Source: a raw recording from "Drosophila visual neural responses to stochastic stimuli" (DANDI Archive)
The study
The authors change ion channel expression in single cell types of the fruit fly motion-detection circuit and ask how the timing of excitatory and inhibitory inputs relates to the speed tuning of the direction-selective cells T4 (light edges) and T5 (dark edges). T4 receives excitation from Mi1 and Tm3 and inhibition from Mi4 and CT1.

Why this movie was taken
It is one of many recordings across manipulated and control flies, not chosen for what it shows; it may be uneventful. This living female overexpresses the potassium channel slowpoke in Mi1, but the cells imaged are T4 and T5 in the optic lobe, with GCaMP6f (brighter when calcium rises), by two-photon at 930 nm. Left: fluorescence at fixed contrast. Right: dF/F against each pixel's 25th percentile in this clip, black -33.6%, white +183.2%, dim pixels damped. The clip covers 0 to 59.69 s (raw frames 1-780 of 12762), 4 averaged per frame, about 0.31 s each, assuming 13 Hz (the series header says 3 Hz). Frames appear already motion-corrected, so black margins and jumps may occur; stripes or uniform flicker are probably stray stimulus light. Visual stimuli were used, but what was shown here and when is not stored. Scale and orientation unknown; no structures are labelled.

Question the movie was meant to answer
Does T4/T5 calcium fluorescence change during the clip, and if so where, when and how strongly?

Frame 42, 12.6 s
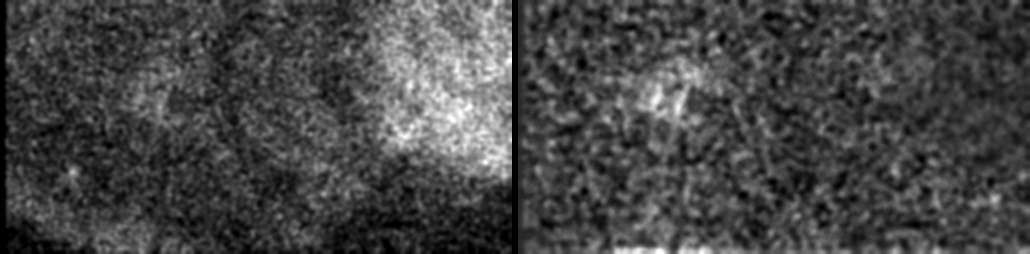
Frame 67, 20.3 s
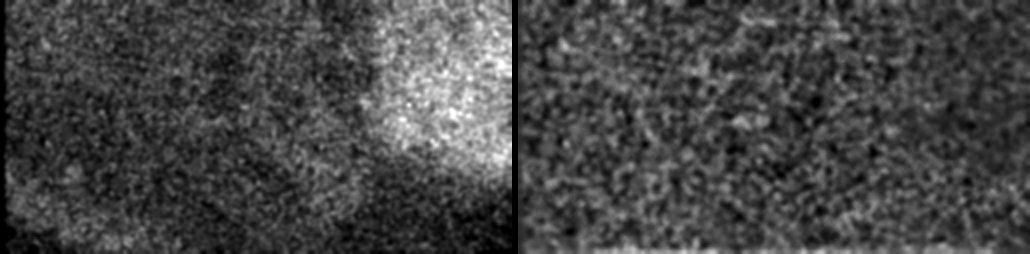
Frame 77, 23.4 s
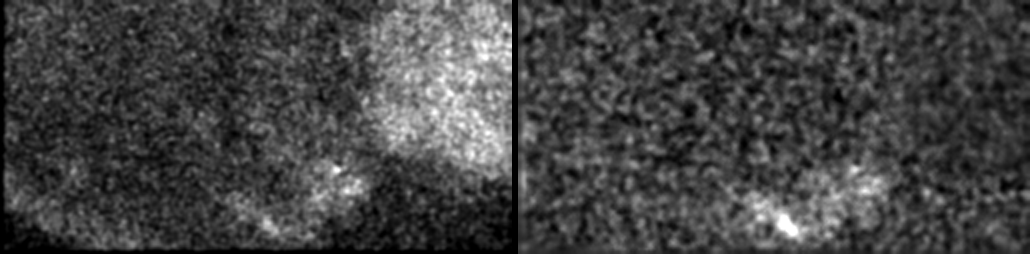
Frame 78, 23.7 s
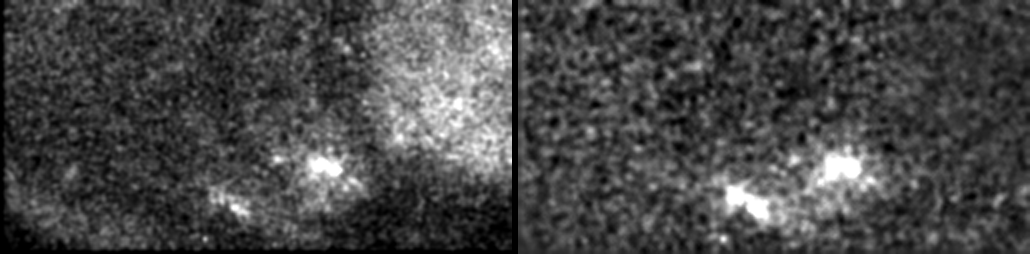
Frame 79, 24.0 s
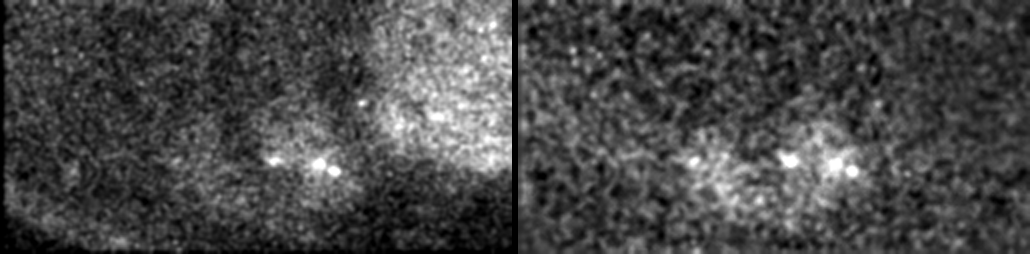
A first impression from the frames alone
The nearer set answers only alternate sweeps, so the clip may be a four-stimulus cycle of direction by edge polarity. Seen: the nearer set is clearly active in sweeps 2 (23.4-25.5 s) and 4 (45.8-48 s) but shows no clear response in sweeps 1 (11.1-13.2 s) and 3 (33.5-35.4 s). The farther band responds every time. Direction runs outward, outward, inward, inward, then outward again in sweep 5, which has no clear nearer-set response by 59.7 s. Direction and nearer-set participation therefore make four combinations, and the fifth sweep looks like a return to the first after about 48 s. Established: T4 prefers light edges and T5 dark edges; their dendrites lie in different neuropils, while their axons share lobula plate layers. Inference: the nearer set may be the dendritic region of one class, silent for the other polarity and mixed for direction, while the farther band is lobula plate receiving both classes. This would explain the alternation, the response to both directions and the lack of separate direction strips in the nearer set. Contrast, speed, stimulus position or focus could also alternate.

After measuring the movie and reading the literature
One cell band answers only dark moving edges
Stray light suggests the fly's screen alternately brightened and darkened as edges swept across it; in this fly one band of motion cells responded only in the 2 darkening sweeps and not in the 2 complete brightening ones, while a second band responded to both, as expected for known T5 and mixed T4/T5 processes.

Missing tests first: there is no stimulus log, no T4-only or T5-only fly, no anatomical label and no later part of the recording (780 of 12,762 raw frames), so cell class and the full cycle are inferred. The dark-only band was not reproduced as such in any of five other flies.

Seen: five calcium waves cross the view. The farther band has a local response in all five. The nearer set is active in both even sweeps, 38.5 and 36.8 raw units, and near noise in both complete odd ones, -0.7 and 5.2, quiet SD 2.5. A small light response remains possible. Waves run one way in sweeps 1-2 and the other in 3-4. Sweep 5 begins where sweep 1 began, then the clip ends.

A slow background offset steps up, down, up, down, up with the sweeps, in 6 of 6 movies. In this movie it hardly scales with brightness (slope -0.039, intercept 24.9), as leaked screen light should; in four others it is less purely additive (-0.070 to -0.109), and in rec_15982536 only 56% of pixels rise. The simplest reading is light then dark edges in each direction. Light leakage itself was not tested independently.

The farther band has direction strips: same-direction maps correlate at 0.70 and 0.66, opposite ones at -0.16 to 0.01. The nearer set does not: opposite dark sweeps correlate at 0.70. That fits lobula plate terminals and T5 dendrites. Left-band strips recur in 3 of 5 other flies. The right band is relatively more dark-preferring than the left in 5 of 5, by little in one, but never dark-only (indices 0.14, 0.40, -0.25, 0.25, 0.16), and in rec_15982828 it favours light and answers light onset. Position alone therefore does not identify the band.

Processing is an unlikely cause: averaging four frames (0.31 s) cannot make a 12 s alternation, the measurements use the fluorescence panel rather than the percentile display, and shifts are at most 0.1 px. A single imaging plane can mix dendrites, axons and out-of-focus light, and may explain differences between flies. The excerpt limits the 48 s cycle to one partial return.

The biology is known: the opened review PMC7069908 gives T4/T5 edge selectivity, dendrite sites and direction layers, and sorting by edges is routine. The source paper could not be read. A Mi1-slowpoke effect is not supported: 2 of 2 other flies of that genotype favour light. What remains is a practical lead, that leaked light may recover stimulus polarity from unlogged recordings.

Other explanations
1. Contrast, speed or position alternates, not polarity: against, luminance steps alternate in 30 of 30 cases and speeds match within each direction. About 0.05. 
2. The slow offset is out-of-focus calcium, not screen light: against, near-additive in main and rec_15982202, same signs in all six; for, less additive in four others. About 0.05. 
3. Focus or motion artefact: against, shifts at most 0.1 px and the farther band responds in the same frames. Under 0.01. 
4. Nearer set is T4 dendrites: wrong polarity in this movie. About 0.03; but the light-favouring right band of rec_15982828 shows bands cannot be assigned by position alone. 
5. Nearer set is T5-biased axons or another part of lobula plate: against, no direction strips (r 0.70-0.76); not excluded without labels. About 0.15. 
6. Mi1-slowpoke weakens T4 here: for, farther band answers light less (index 0.37); against, 2 of 2 other flies of the genotype have light-favouring farther bands (-0.23, -0.20). About 0.05. 
7. Adaptation or internal state: against, locked to luminance sign. About 0.01.

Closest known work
Nearest opened: PMC7069908, review: T4 dendrites in medulla layer 10 and T5 dendrites in posterior lobula; T4 answers ON edges, T5 OFF edges; each lobula plate layer carries one direction (after Maisak et al. 2013, not opened). Same biology; it uses known stimuli and T4- or T5-only drivers. Left as new: only that polarity could be read back from background light in an unlogged clip, which is practical, not biological. 
PMC5582866 (opened): same facts, local spot stimuli. 
PMC13211874 (opened): separates single T4 and T5 terminals by ON/OFF edge and direction responses. 
PMC8371135 (opened): GCaMP6f in T5 dendrites in the lobula, OFF and ON bars. 
PMC10522332 (opened): light/dark edge assignment of T4/T5 regions. 
PMC5047565 (opened): direction maps of T4/T5 terminals with gratings, no polarity.

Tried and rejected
A slow rise of the nearer set in S5 without subtraction (6%, z 3.7): its peak is within the quiet range after subtraction, though its mean is 2.8 SD. Wave slopes for S5 (r -0.42) and nearer S3 (r 0.20): unusable. S5 map correlations with S1 are near zero (0.13) because the clip ends; they give no support to the repeat. Polarity map in rec_15982828 does not repeat between directions (r -0.05; others 0.30 to 0.62). My earlier wording that strips in other flies were clear rested on viewing maps; a check now measures them. A check masks are simple column ranges chosen after seeing response maps, so they are a check, not a blind test. A Mi1-slowpoke cause was rejected. No equivalent bands could be assigned with confidence in rec_15982990 and rec_15982202, so their index comparison is weak.

